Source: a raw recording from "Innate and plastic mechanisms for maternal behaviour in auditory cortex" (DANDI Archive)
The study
Mouse pups away from the nest emit ultrasonic distress calls, and virgin females can learn to retrieve them while co-housed with a mother and litter. The authors imaged calcium in excitatory or inhibitory auditory cortex neurons of female mice during tones, pup calls and tempo-morphed calls, to ask how much call sensitivity is innate and how experience and oxytocin shape it.

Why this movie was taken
It belongs to the set from pup-experienced (co-housed) virgins hearing calls morphed in tempo, that is, with changed intervals between syllables. Mouse EV27 (C57BL/6), left auditory cortex in vivo, two-photon imaging of excitatory neurons; a cell brightens as calcium rises with firing. The indicator is not named. The session name includes 71b, listed as a prototypical call; its other numbers are not explained. One grey panel, 232 frames at about 3.9 per second (0 to 59.14 s), cut from raw frames 364-597 of 2020, so time 0 is not the recording's start. Sound times are not stored and the scale is unknown. A 3-frame (0.8 s) running mean and slight spatial smoothing blur fast events; contrast is fixed; motion and bleaching are uncorrected. The view may be rotated or mirrored.

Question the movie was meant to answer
Do excitatory neurons change brightness while morphed calls are played, and if so which cells, when and for how long?

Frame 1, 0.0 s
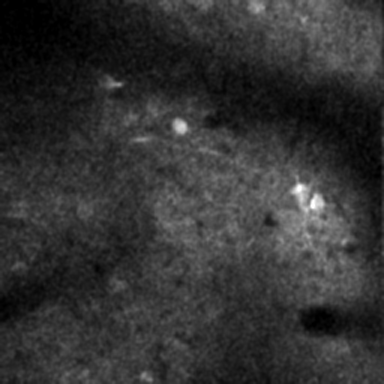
Excitatory neurons of the auditory cortex, in an awake or anaesthetised female (the background does not say), sit here in a felt of their own dendrites and axons, fed by blood vessels. When sound-driven input brings one of these cells to fire, voltage-gated calcium channels open, calcium floods the soma, and the indicator brightens. Pumps and buffers then clear the calcium over a second or so, and the indicator releases it slowly, so brightness outlasts the spikes. The experiment asks whether a virgin that has lived with a mother and pups has cells that respond to distress calls when the gaps between syllables are altered. In other work, cortical call responses are sparse, so few cells should answer any one sound.

At this moment most neurons appear to be at low calcium: the tissue gives an even, dim neuropil glow with few distinct somata. The broad dark bands and the dark oval are probably vessels, which carry no indicator and shadow the tissue below. One smooth, round, evenly filled cell and an adjacent pair with short processes stand out. They may be firing, but heavy expression, or a calcium-loaded unhealthy cell with indicator in its nucleus, would look the same; only change over time can separate these.

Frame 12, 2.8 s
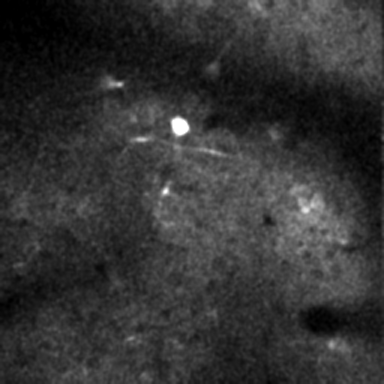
Different excitatory neurons take turns being active rather than firing together. The adjacent pair loses most of its brightness over about 2 s while the tissue around it holds steady, so these cells were probably clearing calcium from spikes fired before the clip began, not just expressing heavily. A neuron at the edge of the dark vessel band brightens by 1.0 s, showing a short process, then fades. The round cell stays flat until 1.8 s, then climbs steeply to saturation by 2.8 s, as expected if a spike burst is loading its soma faster than pumps can clear it. That rules out an inert, permanently calcium-filled cell, though its nucleus may still hold indicator.

At 2.8 s a small spot with a thin process, perhaps a dendrite, lights up below the round cell, and a faint cell with a process emerges within the vessel shadow. A slight focus shift could contribute to these, but not easily to the opposite changes in the somata. Without sound times, call-evoked and spontaneous firing cannot be separated.

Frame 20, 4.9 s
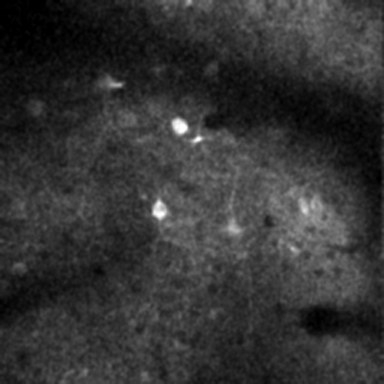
Several excitatory neurons now begin to fire almost together, so "taking turns" describes only the first 3 s. By 3.6 to 4.1 s the long thin process below the round cell and the small spot further down have faded, probably because calcium leaves thin dendrites quickly: they have much membrane, and so many pumps, for little volume. The round soma stays saturated until about 4.1 s and only starts to dim by 4.6 s, suggesting a large calcium load or prolonged firing.

From about 4.6 s, a teardrop-shaped soma with a dimmer centre, probably an indicator-free nucleus, brightens steeply by 4.9 s. A pyramidal-looking neuron brightens along with its long, apical-like dendrite, a small branched process lights up beside the round cell, and a soma far to the side of the round cell appears faintly. Onsets this close suggest shared input, perhaps a call or a spontaneous cortical burst. The dark, indicator-free nuclei in the nearby neuropil keep their positions and depth of shadow, which argues against a focus change.

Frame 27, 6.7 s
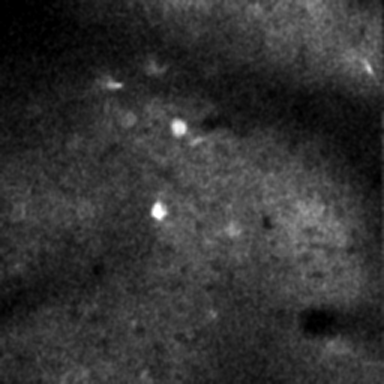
The near-synchronous burst is ending, and the excitatory neurons that took part recover at different rates. The pyramidal-looking neuron holds its calcium signal until about 5.4 s. Its long dendrite then fades, nearly gone by 6.1 s, while its soma is still dimming at 6.7 s, again as expected if thin dendrites clear calcium faster than somata. The teardrop neuron saturates by 5.1 s and barely dims by 6.7 s, so it probably fired more or longer. Its dim centre vanishes, but clipping and out-of-focus cytoplasm could hide a nucleus without indicator. The branched process beside the round cell stays bright until 5.6 s, then falls steeply.

Thin processes of several cells came and went over similar times. Shared input explains this better than a focus shift, because the dark nuclei nearby stay in place while the processes brighten and begin to fade; only a slight softening after 6 s could exaggerate the end of the decline. Meanwhile a second cell in the vessel shadow, a little way from the one seen at 2.8 s, brightens from about 5.5 s, and a process across the vessel lights up from 6.1 s, so activity is moving to other neurons.

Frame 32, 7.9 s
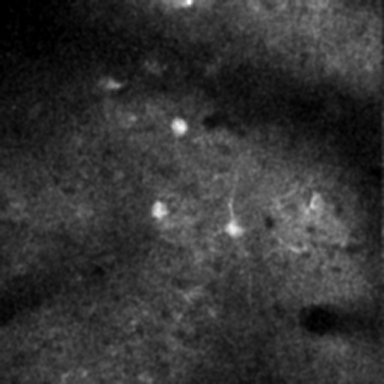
A second wave of near-synchronous firing is recruiting excitatory neurons. The pyramidal-looking neuron, apparently the same cell that fired in the first burst, brightens again from about 7.4 s. Its apical-like dendrite appears at 7.7 s and can be followed farther from the soma by 7.9 s. Spikes invade dendrites within milliseconds, so this lag probably reflects accumulating calcium and faint signal crossing visibility, not the speed of the spike. Processes in the brighter neuropil beyond it also light up from 7.4 s, as does a structure across the vessel, cut off by the field edge, which saturates by 7.9 s.

Meanwhile the teardrop neuron dims clearly, and the processes across the vessel and beside the round cell fade, so the first burst's calcium is still being cleared. Shared input, sound-evoked or spontaneous, could trigger this wave. Sharper neuropil and a widening dark gap near the round cell suggest some focus shift, but the pyramidal soma's strong rise while the teardrop falls favours real firing.

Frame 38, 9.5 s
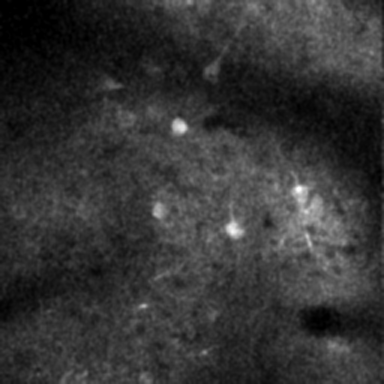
The second wave passes from neuron to neuron rather than ending at once. The pyramidal-looking neuron reaches its peak at about 8.2 to 8.4 s, when its apical-like dendrite is traceable farthest and short basal-like processes show. The dendrite then fades from its far end back to a stub by 9.5 s while the soma stays bright, repeating the first burst's pattern of faster clearance in thin branches.

As it recovers, the vessel-shadow neuron first seen at 2.8 s brightens slowly from about 8.2 s to 9.2 s, with a long dendrite crossing the dark band. Its dim centre suggests a nucleus without indicator, as in a healthy cell. One of the opening pair, in the brighter neuropil, fires again, rising steeply between 9.0 and 9.5 s together with a dendrite segment below it. Its fall and return confirm that its brightness at the start was calcium, not just heavy expression. Staggered onsets of up to a second fit successive sounds or spontaneous firing better than one brief shared input. The teardrop neuron keeps dimming. The nearby dark nuclei do not change, so a focus shift explains little here.

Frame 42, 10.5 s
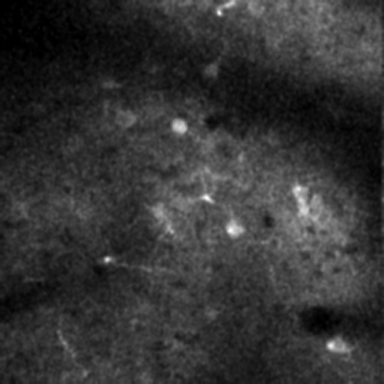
A third near-synchronous event begins as the second wave's cells recover. A neuron beside the dark oval vessel leads, rising from about 9.7 s into a bright, dim-centred soma by 10.5 s, so it was probably firing. Between 10.0 and 10.5 s, a process across the vessel saturates, a spot with a long thin process appears beyond the teardrop neuron, and a branched structure, perhaps a dendritic branch point, lights up between the round and pyramidal-looking cells. A strand beside the teardrop neuron brightens too.

Meanwhile the vessel-shadow neuron and its dendrite fade, as does the dendrite segment in the brighter neuropil; the pyramidal-looking soma dims only slightly, consistent with slower somatic clearance.

Shared input, from a call or spontaneous, could cause this, with calcium entering branches of several cells. A focus shift large enough to swap such widely separated processes should also change the dark nuclei and the ring-shaped quiet somata, and these stay in view at the same places. Nuclei are thicker than dendrites, so a very small shift could still pass unnoticed. The soma's steady rise and the branches' onsets, spread over about half a second, both favour activity.

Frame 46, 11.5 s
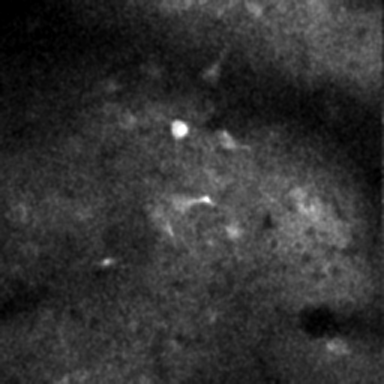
The third event subsides while the round cell fires again and the branches clear calcium at different rates. The pyramidal-looking soma, the dim-centred neuron beside the oval vessel and the opening-pair cell in the brighter neuropil all fade. The long process joined to the bright spot nearly vanishes by 11.3 s, while its spot persists, as expected if calcium clears fastest from thin branches. At the branch point, one fine arm fades from 11.0 s as a softer, thicker region on its other side goes on brightening, so calcium probably enters or lingers longer in the thicker part.

The round cell rises from 10.8 s, is near its peak by 11.0 s and stays there at 11.5 s, and looks slightly wider because its edge is now bright too. A neuron at the vessel edge emerges with a short process from about 11.0 s, and the vessel-shadow cell regains its dendrite. From 11.3 s the tissue does shift sideways briefly and its texture blurs, perhaps from a movement of the animal. The branch point and the round cell had already brightened, so this jolt cannot have caused their rises, though it may distort the last half second.

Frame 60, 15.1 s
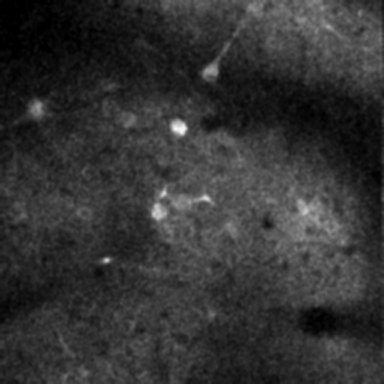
Over this stretch the excitatory neurons pass through a lull and then a fresh burst of probable firing. The branch point and the isolated bright spot fade until about 13.3 to 13.6 s, and the vessel-edge neuron is nearly lost by 12.8 s, as calcium is cleared. The branch point then flares again to a peak near 14.4 s, the small process above the teardrop soma peaks at the same time, and the spot follows by 15.1 s. Rises of about half a second with slower falls are what calcium entry and clearance produce, and the dark nuclei stay in place, so the return of these branches is probably new activity rather than a revisited depth. Their common timing suggests shared input.

The vessel-shadow neuron fires in two bouts: its soma and dendrite brighten to 12.8 s, dim by 14.3 s and brighten again by 15.1 s. The teardrop soma, faint at 13.6 s, is bright at 15.1 s, shortly after the process above it peaks. The neuron far to the side, faintly seen at 4.9 s, rises steeply from 14.1 s and shows processes by 15.1 s. The round cell dims, then briefly brightens near 14.1 s. Whether a call drove this is unknown.

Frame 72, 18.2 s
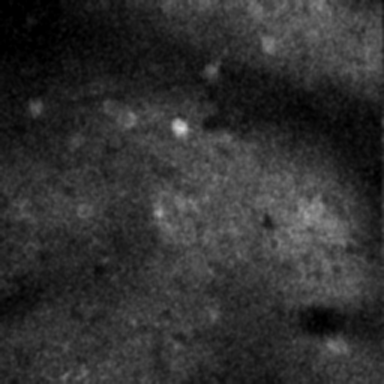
The excitatory neurons that were bright at 15.1 s now mostly recover, as pumps and buffers clear calcium with little new firing to replace it. The neuron far to the side of the branch point loses its processes and some of its brightness by 16.1 s. The vessel-shadow neuron peaks at about 15.4 s, then dims slowly, its dendrite shortening to a faint stub by 18.2 s. The teardrop soma beside the branch point reaches its peak at 15.6 s, after the branches, and then fades. The branch point, its strand and the isolated spot lose most of their signal gradually by about 17 s. Similar neuropil brightness makes bleaching an unlikely cause, and the fading precedes the brief softening of fine texture near 18.2 s, so defocus exaggerates only the last moments.

Against this fall, a soma across the vessel brightens by 17.2 s, and the neuron beside the oval vessel, probably the one active at 10.5 s, brightens to a modest peak near 17.8 s. Both dim by 18.2 s, which suggests a sparse response in two neurons, though no sound can be assigned. The round cell dims only slightly, so persistent calcium loading or heavy expression remains possible.

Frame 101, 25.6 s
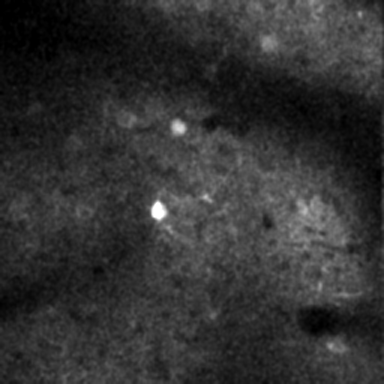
One excitatory neuron now dominates, probably because it fires in two bouts, the second much stronger. The teardrop-shaped soma below the round cell, the one fading beside the branch point at 18.2 s, is barely visible at 20.7 s. It brightens by 22.0 s, dims slightly by 23.0 s, then saturates by 24.3 s and stays saturated. New spikes adding calcium faster than it can be cleared would explain this. A focus shift hardly would, since the round cell and nearby neuropil change little.

The neuron beside the oval vessel also rises twice, at 19.5 s and more strongly with processes at 23.0 s, before dimming, so its peaks do not match the teardrop cell's. One of the opening pair rises near 20 s, and the soma across the vessel brightens repeatedly, most at about 24.6 s. Small spots and processes in the brighter neuropil flare at about 22.0 s. The vessel-shadow neuron shows a long dendrite at 19.5 s and declines steadily until nearly invisible at 25.6 s, as a cell does when it stops firing, while the branch point begins a separate, smaller rise. Such staggered, repeated activity could be call-driven or spontaneous.

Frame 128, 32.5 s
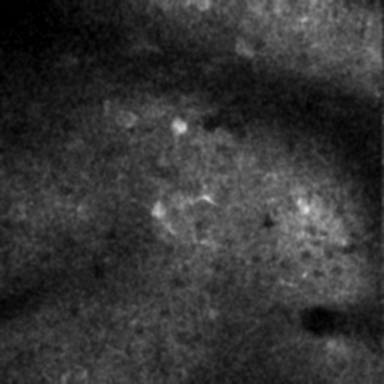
The teardrop neuron finally recovers, probably because its firing stops or slows and pumps catch up with its calcium load. Its soma is still saturated at 29.2 s, about 5 s after first clipping, then falls steeply by 30.5 s and is faint at 32.5 s. So long a plateau suggests sustained or repeated spiking, though clipping hides any separate bouts. The round cell fires a small, separate bout: it brightens within half a second to a peak at 28.4 s and is back near its earlier level by about 30 s.

The branch point is dim again by 27.9 s, flares at 29.4 s and rises once more by 32.5 s, and the isolated spot flares near 29 s. The dark nuclei nearby keep their contrast throughout, so these are probably repeated calcium events in the branches rather than refocusing. A thin strand below the teardrop soma also shows at about 32 s.

As the teardrop neuron declines, one of the opening pair, at the edge of the brighter neuropil, lights up at 30.2 s and fades while an elongated cell beside it brightens by 32.5 s. The neuron beside the oval vessel flares briefly at 31.2 s. Activity thus remains sparse and staggered, with no sound assignable.

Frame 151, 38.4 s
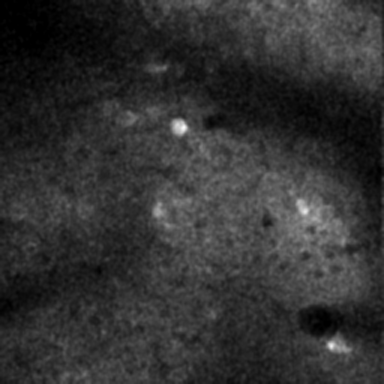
The neuron beside the oval vessel probably fires in two bouts again, the second stronger, as it did at 19.5 and 23.0 s. Its soma brightens modestly by 34.8 s and dims by 36.1 s, so calcium clearance briefly outpaces entry. By 37.4 s it brightens strongly, and it stays bright with a short process at 38.4 s. The small dark nuclei in the nearby neuropil look the same throughout while this soma differs greatly, which favours firing over refocusing.

The elongated cell in the brighter neuropil peaks near 33 s, fades until 36.1 s and returns by 37.4 s. Because the nuclei around it do not blur in step, this too is probably firing, and its second rise may reflect input shared with the vessel-side neuron.

The branch point peaks near 33.0 s and is lost by 36.4 s. A short process below the teardrop soma flares at 34.8 s, and the soma itself brightens weakly at about 35.1 and 36.8 s before dimming. The process clears well before these small somatic bouts end, consistent with faster dendritic clearance. Activity remains sparse, with no sound assignable.

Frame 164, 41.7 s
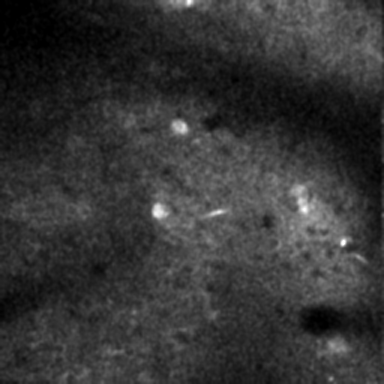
The teardrop neuron probably fires another strong burst, shorter than the one near 24 to 29 s. Its soma, dim at 38.9 s, saturates by 39.4 s and shows a short process pointing toward the round cell. By 41.2 s it is dimming, so clearance overtakes calcium entry after about 2 s. Neighbouring neuropil and the round cell barely change, which favours spiking over refocusing.

A small process beside the round cell brightens with it, then fades by 40.7 s while the soma is still saturated. A process there also lit with the teardrop soma near 4.9 s, yet it stayed dark through the neuron's long burst at 24 to 29 s. It may therefore belong to another cell that sometimes shares input, rather than to the teardrop neuron.

Meanwhile the neuron beside the oval vessel recovers. The elongated cell stays bright as its neighbour from the opening pair rises to a peak near 41.0 s. From 41.5 s a short thin process between the teardrop and pyramidal-looking cells, a new spot and strand at the edge of the brighter neuropil, and a structure cut off by the field edge across the vessel light up together. The dark nuclei remain in place, so shared input to several cells explains this better than a focus shift.

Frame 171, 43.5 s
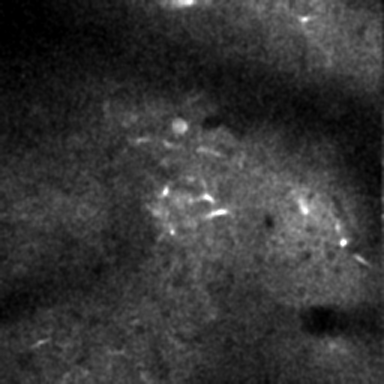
The teardrop neuron finishes recovering while a set of thin processes, probably dendrites, takes over as the brightest tissue. Its soma dims steadily from 41.7 to 43.0 s, as expected when pumps clear calcium after a burst, and is barely distinguishable by 43.5 s. The neuron beside the oval vessel fades too.

The short thin process that lit at 41.5 s is bright by 42.0 s and stays so, while the new spot and strand beside the brighter neuropil strengthen. These two lie across the tissue from the isolated spot seen at 10.5 and 15.1 s, which stays dark. From 43.0 s the branch point flares, with small spots around the fading teardrop soma, short segments below the round cell and a structure across the vessel. The onset is in two steps, about a second apart, and no soma brightens clearly with it. A shared volley arriving on dendrites, or dendritic calcium events in several cells whose somata lie outside the plane, could do this. The dark nuclei stay visible in the same places, so a new depth is less likely, although fine texture differs slightly and a small movement cannot be excluded.

The elongated cell outlasts its fading bright neighbour, supporting two separate structures. No sound can be assigned.

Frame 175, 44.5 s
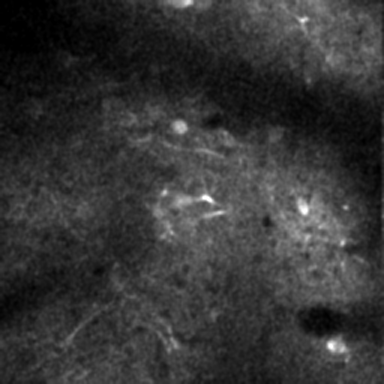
The neuron beside the oval vessel probably begins another bout of firing while calcium moves through a changing set of dendrites. Its soma, a dim blur until 43.8 s, brightens at each step to near saturation by 44.5 s and gains a short process, as expected if repeated spikes add calcium faster than pumps remove it. Similar rises near 23 and 37 s make this one of the more consistently active cells.

The earlier dendrites are recovering. The spot and strand beside the brighter neuropil fade from 44.0 s and the short thin process near the branch point dims, while the branch point itself stays bright. New ones take over: long, gently curving processes appear far below the teardrop cell's position by 44.3 s, with a soft soma brightening near their upper ends, and short segments below the round cell join into one strand at 44.5 s, along the course of the process seen at 2.8 s. Soma and processes rising together favour firing of a cell there. Texture sharpens slightly over the same second, but the same dark nuclei and quiet somata remain, so a change of depth explains little of this exchange. No sound can be assigned.

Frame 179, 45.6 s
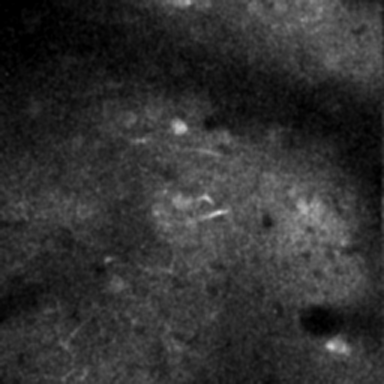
The excitatory neurons enter a quieter second, with little new somatic firing, and the dendrites that lit earlier clear their calcium. The neuron beside the oval vessel stays bright but dims slightly by 45.6 s, as expected if spiking has slowed and its large soma is clearing calcium gradually. The elongated cell falls faster, from near saturation at 44.8 s to a faint patch by 45.6 s. Its outline dissolves into the neuropil as it does so, but the dark nuclei around it keep their places, so clearance after firing is the better explanation.

The dendrites behave differently from one another. The branch point dims to a thin hook while the short process next to it brightens again by 45.6 s, so the two probably belong to separate cells or receive separate input. The long curving processes break up from 45.1 s while the soft soma near their upper ends is only just past its peak, again fitting faster clearance in thin branches. The structure across the vessel disappears, and the strand below the round cell brightens briefly and fades. At 45.6 s the isolated spot seen at 10.5 and 15.1 s starts to rise again. The round cell barely changes. No sound can be assigned.

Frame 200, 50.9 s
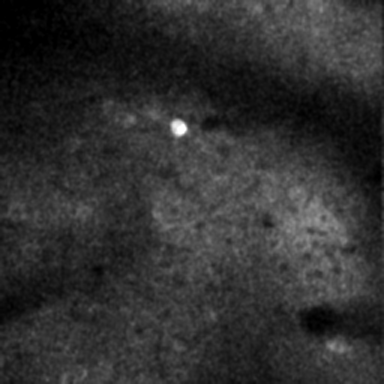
The round cell now probably fires its strongest burst since the opening seconds. Its soma is steady and moderately bright until 48.1 s, then saturates by 49.2 s while thin, broken strands, probably its dendrites, appear below it. Spikes loading soma and dendrites together would explain this. The strands are gone by 50.2 s, but the soma is still very bright at 50.9 s and only starting to dim, as expected if thin branches clear calcium faster. Nearby neuropil and dark nuclei barely change, so refocusing is unlikely, and so large a rise argues again against a permanently calcium-filled cell.

Before this, activity ebbs: the branch point and neighbouring short process fade by 48.1 s, and the isolated spot, which peaks with its long strand at 46.1 to 46.6 s, is largely cleared by 49 s. This is the same spot and strand that flared near 11 s, firing here without the branch point, so the two structures are probably independent. The neuron beside the oval vessel also dims, then recovers modestly at 49.2 to 50.2 s, overlapping the round cell's burst. That could mean shared input, but one coincidence is weak evidence. No sound can be assigned.

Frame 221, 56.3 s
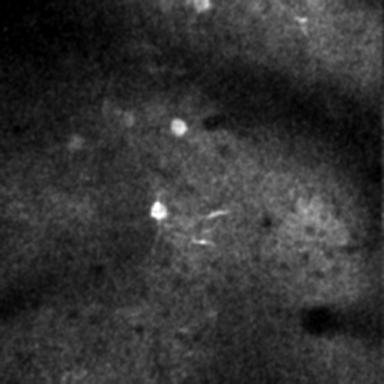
After about 2 s with little new firing, two excitatory neurons probably fire one after the other, the teardrop neuron more strongly. A soma far to the side of the round cell brightens from 53.0 s to a peak near 53.5 s, with a long dendrite and finer processes. It lies clearly apart from the side neuron active at 15.1 s, so it is another cell, not seen firing before. Its dim centre suggests a nucleus free of indicator. The dendrite is gone by about 54.3 s while the soma fades until 56.3 s, consistent with faster clearance in thin branches. The teardrop neuron, not distinguishable at 55.3 s, saturates by 56.3 s with processes at both ends; its steadier surroundings favour a spike burst over refocusing.

The round cell has dimmed only modestly since its burst, far more slowly than the side neuron, which loses half its signal in about 1.3 s. Continued firing could explain this, as could indicator saturation or heavy expression, which buffers calcium; the round cell's small bout at 28.4 s cleared within about 2 s.

Beside the teardrop cell, one strand brightens at 53.5 s, then two shine together by 56 s, while structures across the vessel appear by 55.6 to 56.3 s. The dark nuclei stay unchanged, so shared input fits better than motion. No sound can be assigned.

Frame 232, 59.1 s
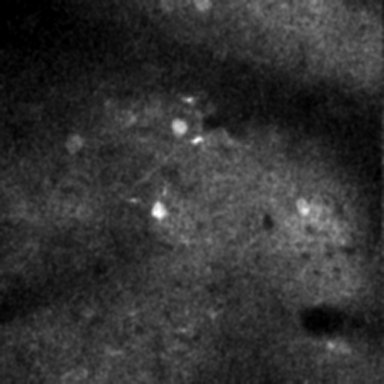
The teardrop neuron peaks and begins to recover, probably after a burst lasting about a second. Its soma is fullest at 56.8 to 57.3 s, with a bright process toward the round cell. The thin processes on its opposite side fade by 57.3 s and the bright one weakens by 57.9 s, while the soma is only modestly dimmer at 59.1 s, again fitting faster dendritic clearance.

As it declines, the elongated cell brightens from 57.3 s and stays bright, and a soft patch appears beside the oval vessel, so activity may be passing to other neurons. The process beside the round cell lights up only from 58.1 s, joined by a thin arc to another spot. Its lag of nearly 2 s behind the teardrop soma strengthens the view that it belongs to a different cell. It rises within half a second at the place where it flared near 5 and 40 s, and the dark nuclei stay unchanged, so this is probably calcium entry rather than refocusing.

The round cell keeps dimming slowly. Over the clip, a limited set of neurons fires, some repeatedly, but without sound times none can be called call-responsive.

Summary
Excitatory neurons fire when excitatory input outweighs inhibition. Calcium then enters, brightening the indicator, and is cleared over seconds. Here activity is sparse and mostly staggered. An adjacent pair of somata dims during the first 2 to 3 s, and one of them fires again near 9.7, 20, 30 and 41 s. The round cell brightens at 2.8 s, 11 s and briefly at 28.4 s, and strongly again at 49.2 s. The pyramidal-looking neuron rises near 5 s and 8 s. A vessel-shadow neuron is active from about 9 to 20 s. The teardrop neuron dominates, with strong events near 5, 24 to 29, 39 to 41 and 56 to 59 s and weaker ones at 15.6 s and 35 to 37 s. The neuron beside the oval vessel brightens often, notably near 10, 20, 23, 31, 37 and 44 s. Two different side neurons fire once each in earnest, at 15 and 53.5 s.

Thin processes often fade before somata, fitting faster clearance. Dark nuclei and quiet ring-shaped somata keep their places and contrast throughout, apart from brief jolts or blurs near 11.5 and 18.4 s, so the imaged plane is nearly constant and most flaring processes are probably calcium events. A very small depth shift could still affect the finest branches. The neuropil stays similarly bright, so general bleaching explains little.

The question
Partly. Several excitatory neurons change brightness during the clip, but the movie cannot show that morphed calls cause this. The best case is the teardrop neuron: it is saturated at 25.6 s, hard to distinguish at 43.5 s and bright again at 59.1 s, while surrounding neuropil changes little. Its strong events last about 3 to 7 s. The round cell's saturation at 49.2 s, the pyramidal-looking neuron near 8 s and the repeated rises of the oval-vessel neuron are also probably firing. The somata overlap in time no more than clearly expected by chance, whereas thin processes brighten together more than chance, mainly at 43 to 45 s. Without sound times or a silent control, neither call responses, latencies nor tempo preference can be assigned, and one clip says nothing about experience.

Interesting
1. The teardrop neuron's strongest rises start near 4.6, 22.0, 39 and 56 s, about 17 s apart, which invites the idea of a repeated stimulus or slow rhythm. The movie does not support it well: there are only four such events, weaker bouts fall between them at 15.6 s and 35 to 37 s, and the neuron's signal is only weakly related to itself 17 s later. Align the full recording to sound times and compare silent periods.

2. The round cell fills evenly and takes about 7 s to lose half its signal after 49.2 s, while the side neuron of 53.5 s took about 1.3 s. Its own small bout at 28.4 s cleared within about 2 s, so a constant defect in calcium extrusion is not the simplest cause; continued firing or indicator saturation after a large burst fits better, and heavy expression remains possible. Clipping limits the comparison. Test with simultaneous electrophysiology and unclipped decay measurements.

3. Fine processes brighten in steps at 41.5, 43 and 44.3 s, the middle set without matching somatic rises. Dendritic calcium in several cells, from shared input, is the likelier reading because the nuclei stay in view, but fine texture changes slightly then and the finest branches could be affected by small movement. Test with a calcium-insensitive structural marker and fast volumetric imaging.

